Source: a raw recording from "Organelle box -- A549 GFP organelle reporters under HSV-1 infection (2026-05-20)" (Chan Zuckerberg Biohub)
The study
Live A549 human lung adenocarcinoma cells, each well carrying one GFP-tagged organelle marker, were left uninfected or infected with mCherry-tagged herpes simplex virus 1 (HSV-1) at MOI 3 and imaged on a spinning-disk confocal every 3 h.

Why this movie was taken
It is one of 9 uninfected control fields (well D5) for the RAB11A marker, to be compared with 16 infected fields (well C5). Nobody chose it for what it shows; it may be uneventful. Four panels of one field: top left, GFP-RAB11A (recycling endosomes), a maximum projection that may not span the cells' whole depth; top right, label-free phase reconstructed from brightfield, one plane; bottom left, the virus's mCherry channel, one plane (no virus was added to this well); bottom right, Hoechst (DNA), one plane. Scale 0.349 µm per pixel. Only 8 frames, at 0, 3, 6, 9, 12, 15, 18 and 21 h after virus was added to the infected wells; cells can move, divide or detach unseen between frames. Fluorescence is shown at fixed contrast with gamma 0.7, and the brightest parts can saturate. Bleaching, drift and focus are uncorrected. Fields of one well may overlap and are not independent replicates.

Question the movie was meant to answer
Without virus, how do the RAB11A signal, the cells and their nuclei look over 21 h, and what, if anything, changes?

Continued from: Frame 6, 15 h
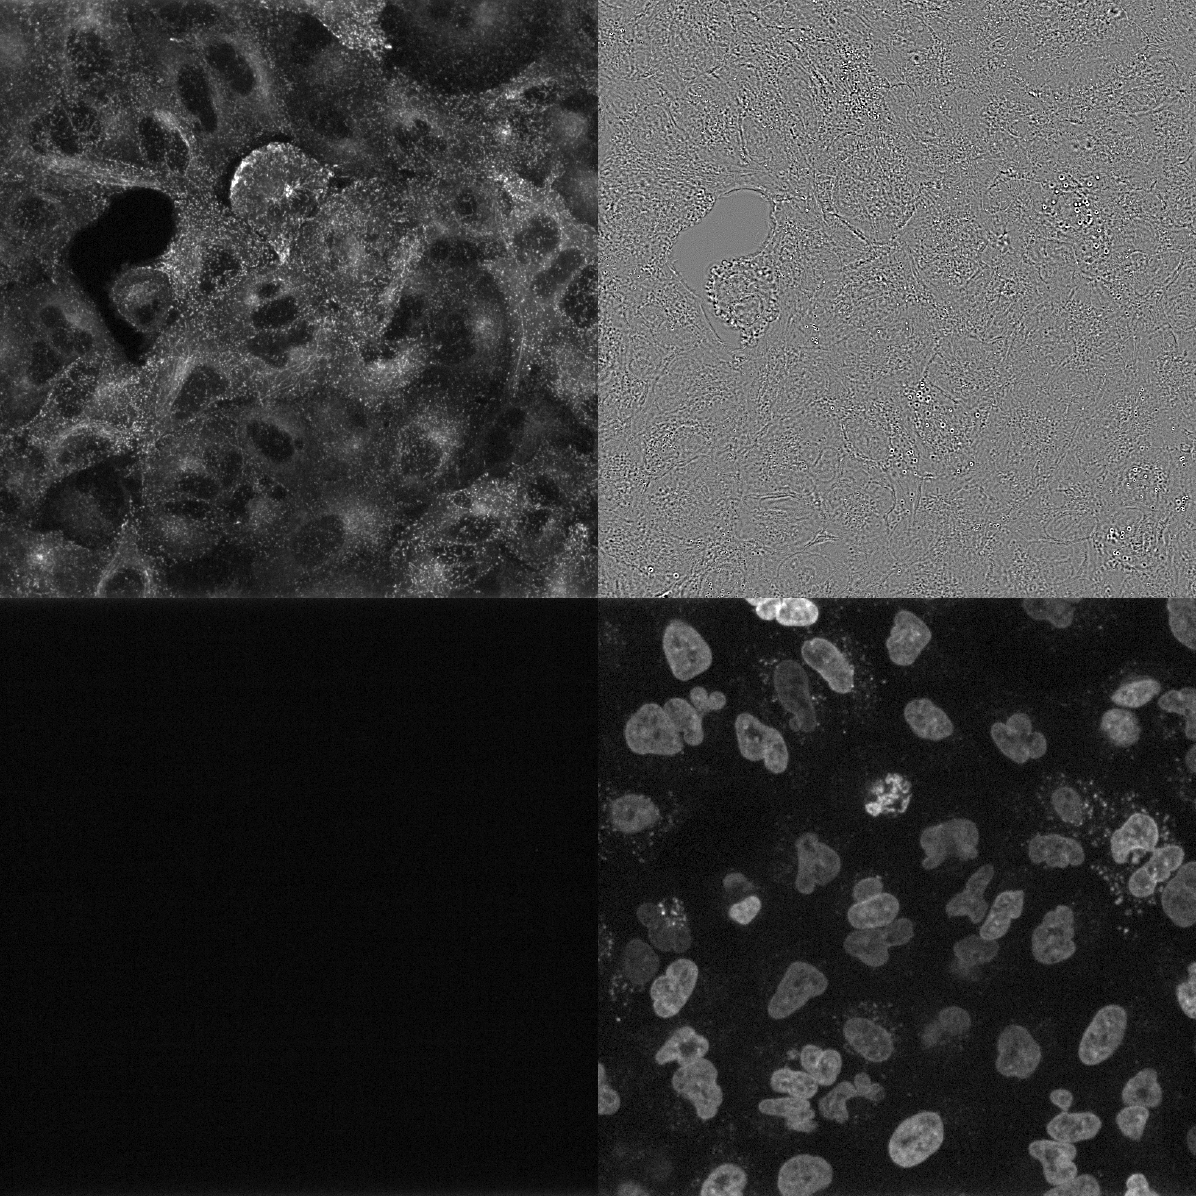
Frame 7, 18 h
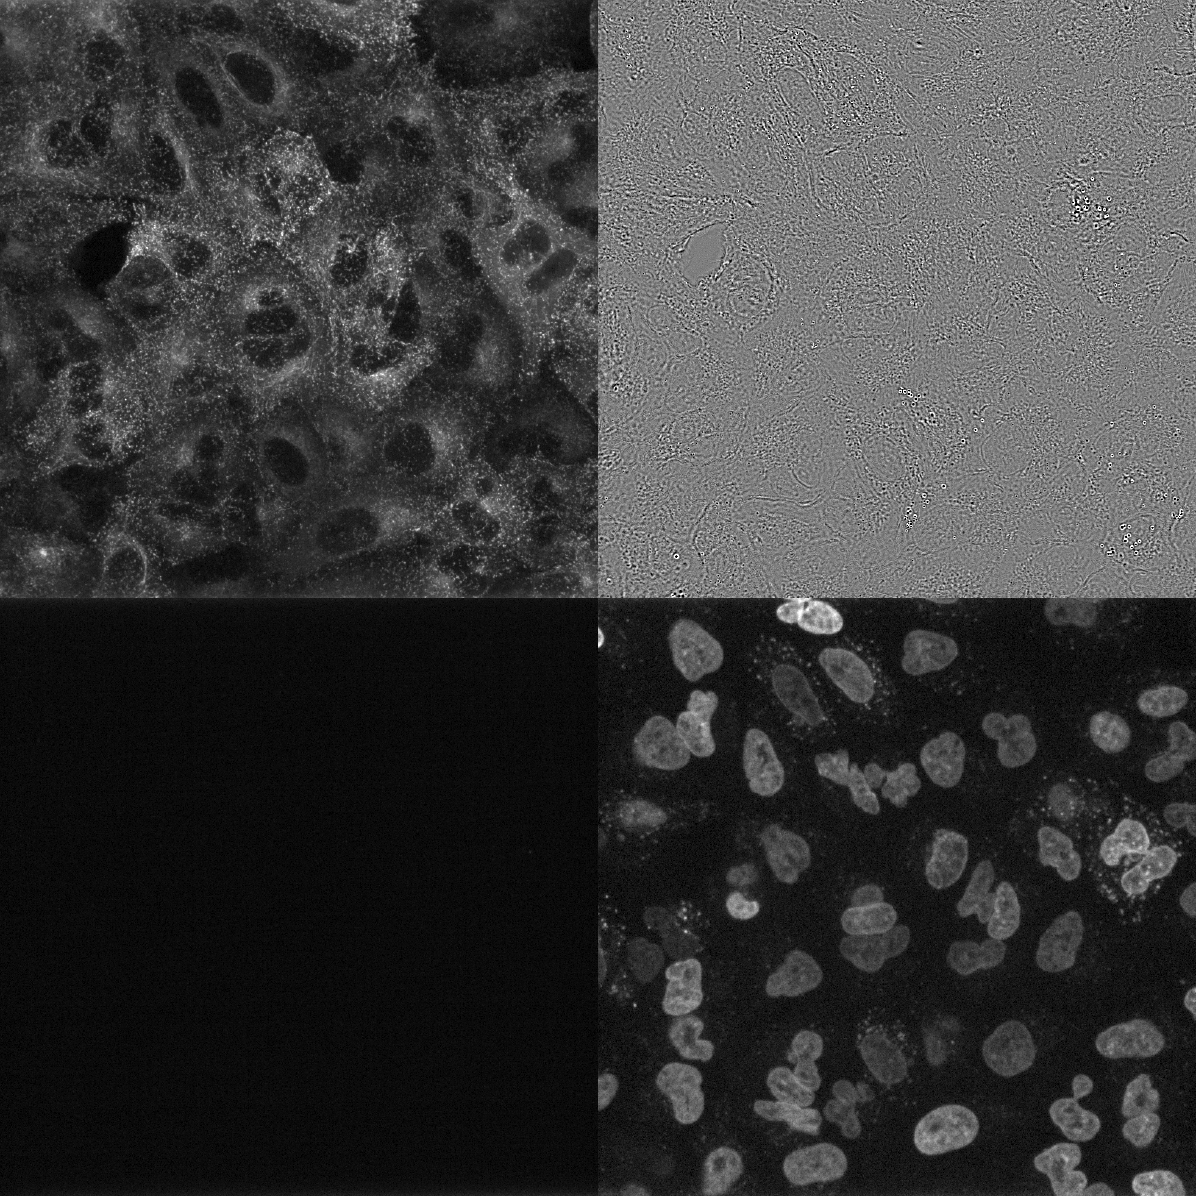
The cell that was condensing its chromosomes at 15 h has left mitosis, but not cleanly. In place of the thread-like chromosomes are decondensed, lobed pieces in roughly two groups about 17 µm apart. This is another site where mitosis gives way to lobed nuclei, here with the condensed stage caught beforehand, supporting faulty exit as their source, probably through chromosomes enclosed in separate envelopes. Whether the cell also divided is unclear. Its RAB11A has redistributed from the bright margin and tips into scattered puncta, consistent with respreading and resumed interphase recycling.

Some indented or lobed nuclei elsewhere now have smoother outlines, so part of that irregularity is probably reversible deformation or rotation rather than fragmentation.

The body in the gap has flattened and lost much of its granularity. Its two nuclei remain about 10 µm apart within one apparent outline, which modestly favours a binucleate cell. RAB11A is bright where cells border the shrinking gap. Puncta are also denser among a central group of nuclei, perhaps from clustering or greater cell thickness. No clear mitotic figure is visible, and mCherry stays dark.

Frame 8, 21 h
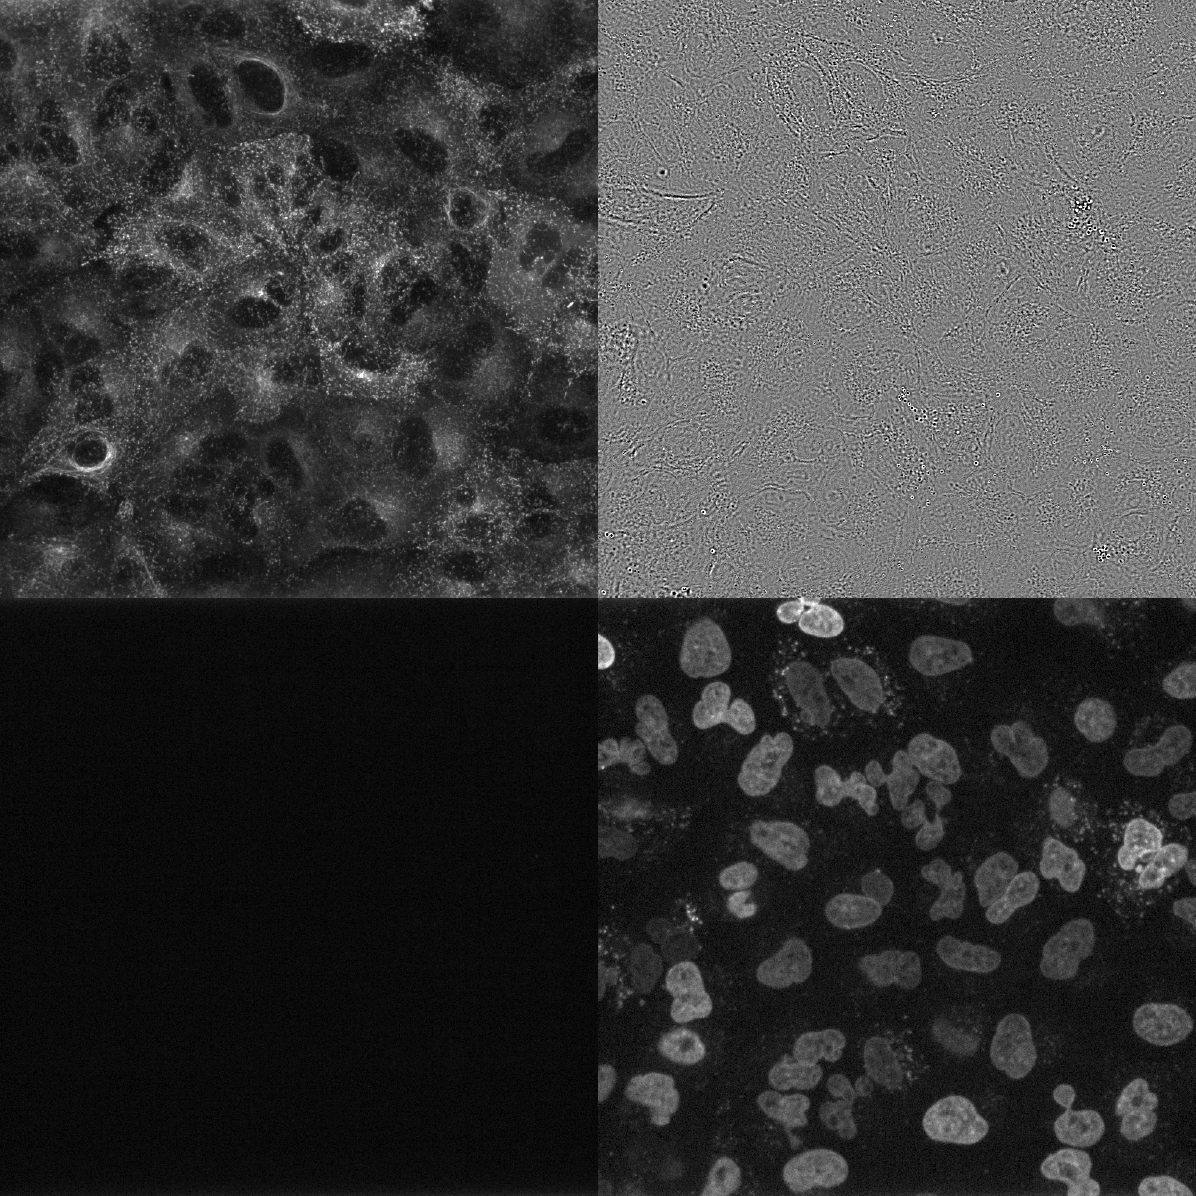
The cells have closed the last clear gap, so the culture has gone from a loose island to a near-continuous sheet. The body that sat there has spread and lost its granular look. Its two nuclei, now similarly bright, remain about 10 µm apart, still favouring a binucleate cell.

Faulty mitotic exit may have occurred again unseen. In the central sheet, a smooth oval nucleus is missing, and two lobed nuclei lie about 26 µm apart on either side of its former position, though migration of neighbouring nuclei could also explain them.

RAB11A has drawn close around some nuclei. Near the lower-left edge, a cell has contracted into a spindle with a bright ring around an intact nuclear shadow; its formerly C-shaped nucleus is now oval. Thinner rims surround one nucleus of the speck-bearing top pair and the nucleus of a granule-filled cell that also carries Hoechst specks. The chromatin in all three is uncondensed, so this more likely reflects contraction or perinuclear clustering of endosomes than entry into mitosis.

Elsewhere RAB11A still marks puncta and compact perinuclear foci. With mCherry dark, division, lobed nuclei and RAB11A redistribution all belong to the uninfected baseline.

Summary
These uninfected A549 cells kept cycling, migrating and recycling membrane for 21 h. RAB11A, the recycling-endosome GTPase, marked scattered puncta and perinuclear clusters in interphase cells. It also concentrated in a cell facing the island, at a tip touching it (0 h), a broad free front (3 h) and the regained contact (6 h), probably delivering membrane or adhesion proteins.

A probable new daughter pair was present at 0 h. A cell at the island's edge reached metaphase at 3 h and had left two probable daughter nuclei by 6 h. Mitotic or telophase cells appeared in every frame from 3 to 15 h. Contracting mitotic cells lost the RAB11A nuclear shadow and often brightened at their margins or pointed ends; puncta scattered again as they respread.

Some exits went wrong: a 9 h telophase pair had multilobed nuclei by 12 h, and chromosomes condensed at 15 h had become lobed pieces by 18 h. Others left smooth nuclei. An isolated rounded cell was in telophase at 12 h, but its nuclei then stayed together. Proliferation and spreading took cell cover from about two-thirds of the field to nearly all of it.

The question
The movie answers the question partly. RAB11A stays punctate and perinuclear from 0 to 21 h, without a field-wide reorganisation, but individual cells redistribute it with protrusion, mitosis and respreading, and a few ring their nuclei with it at 18-21 h. Most gaps close by 15 h and the last by 21 h. Many nuclei are interphase ovals, yet lobed or fragmented ones are present from 0 h, here and in two other control fields, so they are not by themselves a sign of infection. The mCherry channel stays at background. In one infected field, by contrast, the cells retract and many gather RAB11A into large bright bodies, which never appear here.

Mean GFP over the cells falls by about 15%, nearly all by 6 h, then holds steady; nuclear Hoechst falls by about 30%. The two other control fields fade similarly, so bleaching, spreading and focus could explain it, and a true loss of RAB11A is not shown. Three-hour gaps hide most mitotic outcomes, and one field cannot give baseline rates.

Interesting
1. Lobed nuclei follow condensed or telophase chromatin at two sites (9-12 h and 15-18 h), and probable unseen or just-finished divisions at two more (0-3 h and 9-12 h); a small chromatin body stays beside one nucleus near the lower edge from 12 to 21 h. Chromosomes may be enclosed separately; moderately sure. Hoechst with illumination could contribute (a related probe, SiR-Hoechst, gives light-dependent anaphase bridges, PMC10509460), or the GFP line itself. Image H2B and lamin every few minutes, with unstained and parental controls.

2. The rounded cell survived at least 9 h detached from its neighbours, pinched into two bodies at 12 h, then showed one outline at 15 h with two nuclei about 10 µm apart to 21 h. Weak adhesion may have let the furrow regress; fairly sure of two nuclei, unsure of binucleation. Use a membrane marker in z-stacks, and compare adherent with confined or low-adhesion cells.

3. Cytoplasmic Hoechst specks recur in a minority of cells, including a top pair at 0-21 h, and pass to both daughters of one dividing cell (6-12 h). They could be lysosomal dye or mitochondrial DNA; sure of the pattern, not its identity. Co-stain with LysoTracker and TFAM.

